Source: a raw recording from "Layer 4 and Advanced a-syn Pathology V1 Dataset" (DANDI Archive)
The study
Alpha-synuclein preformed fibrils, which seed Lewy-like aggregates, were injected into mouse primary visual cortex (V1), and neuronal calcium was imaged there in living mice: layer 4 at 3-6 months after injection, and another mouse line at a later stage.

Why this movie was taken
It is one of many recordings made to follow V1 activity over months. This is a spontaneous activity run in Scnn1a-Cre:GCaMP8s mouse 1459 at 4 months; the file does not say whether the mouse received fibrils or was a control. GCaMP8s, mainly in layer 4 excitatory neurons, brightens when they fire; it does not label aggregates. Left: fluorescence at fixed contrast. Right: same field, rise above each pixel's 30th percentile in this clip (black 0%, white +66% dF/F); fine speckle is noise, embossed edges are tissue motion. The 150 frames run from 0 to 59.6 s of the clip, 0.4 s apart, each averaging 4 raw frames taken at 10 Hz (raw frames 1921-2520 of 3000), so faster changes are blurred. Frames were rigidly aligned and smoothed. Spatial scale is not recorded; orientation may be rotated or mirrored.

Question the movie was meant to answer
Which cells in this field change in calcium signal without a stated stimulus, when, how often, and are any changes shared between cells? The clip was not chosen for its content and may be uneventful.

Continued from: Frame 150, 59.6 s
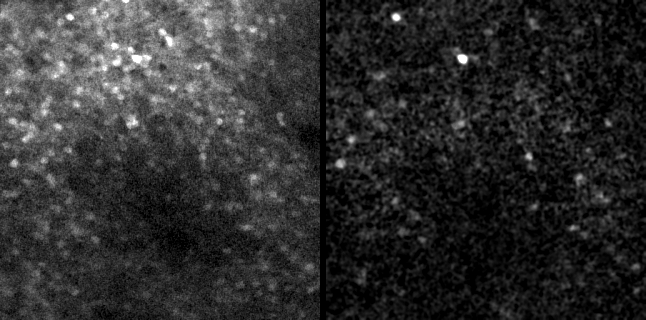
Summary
Layer 4 excitatory neurons receive thalamic and recurrent input. Spiking admits calcium, GCaMP8s brightens, and the signal falls as calcium is cleared. Here activity stayed sparse and kept changing hands. A patch-edge cell led at 0 s and stayed raised until about 8 s. Several cells rose loosely together near 6.4 s and dispersed by 8 s. Firing then moved along the right flank (9–11 s), while a dim-zone margin neuron stayed active, with dips, from about 13 to beyond 28 s. Recruitment widened briefly at 31–32 s around a close dense-patch pair. A lower-right neuron then took over, stayed high to about 47 s, lost more than half its signal by 49.2 s, recovered by 50.8 s and later waned. A right-margin pair was active with it at 36–40 s and, less closely matched, at about 44–51 s. Wider recruitment came at 45–47 s, and a bright dense-patch soma fired from 58.8 s. The field's overall brightness rose and fell by up to about 10%. The dips at 14.4, 52.4 and 55 s dimmed every region, the dim zone included, so they were probably largely optical. Some lifts, as at 31–32 s, were regional and could be neuropil calcium; sharpness did not fall with them, so defocus is an unlikely general cause, though streaks show some movement.

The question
Partly answered. Many separate neurons change without a stated stimulus. Some give one transient lasting 1–2 s, some fire in repeated bouts, and a few stay raised for ten seconds or more; 0.0, 23.6, 34.8, 45.2 and 59.6 s show largely different active cells. Most onsets are staggered. Sharing is best supported by the right-margin pair, and by the recruitment at 45.6–46.0 s, when more cells start than independent firing would give; 31–32 s is weaker, and 6.4 s is within chance. A far upper left and an upper right margin cell also share a slow envelope at about 20–30 s. No whole-network burst was clear. Exact rates and spike timing are not resolved, because frames are averaged and one minute offers few repeats. Treatment effects cannot be judged.

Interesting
1. The lower-right neuron stays raised for most of 33–59 s, yet falls and recovers around 48–51 s. It may receive persistent drive or be unusually excitable; impaired calcium handling is less likely given that fall. I am moderately sure it spikes repeatedly. Spike inference on the raw frames, other sessions and targeted cell-attached recording would test this.

2. The right-margin pair starts within half a second and tracks closely at 35–42 s (correlation about 0.9), but much less before (0.3) and after (0.5). This could reflect shared thalamic input or local coupling that acts intermittently. The close dense-patch pair separates too: one cell fires alone at 46 s. I am fairly sure of the joint episodes, but not of lasting links. Correlations across the full recording against time-shuffled controls, with running and pupil tracking, would test it, followed by paired recordings.

3. Many of the brightest dense-patch somata rise little, yet one fires strongly at 58.8–59.6 s. Brightness may therefore reflect expression or resting calcium, and bright cells can still respond. I am fairly sure brightness is a poor guide to firing. Comparing baseline with event rate, using a calcium-independent marker or lifetime imaging, would separate the causes.

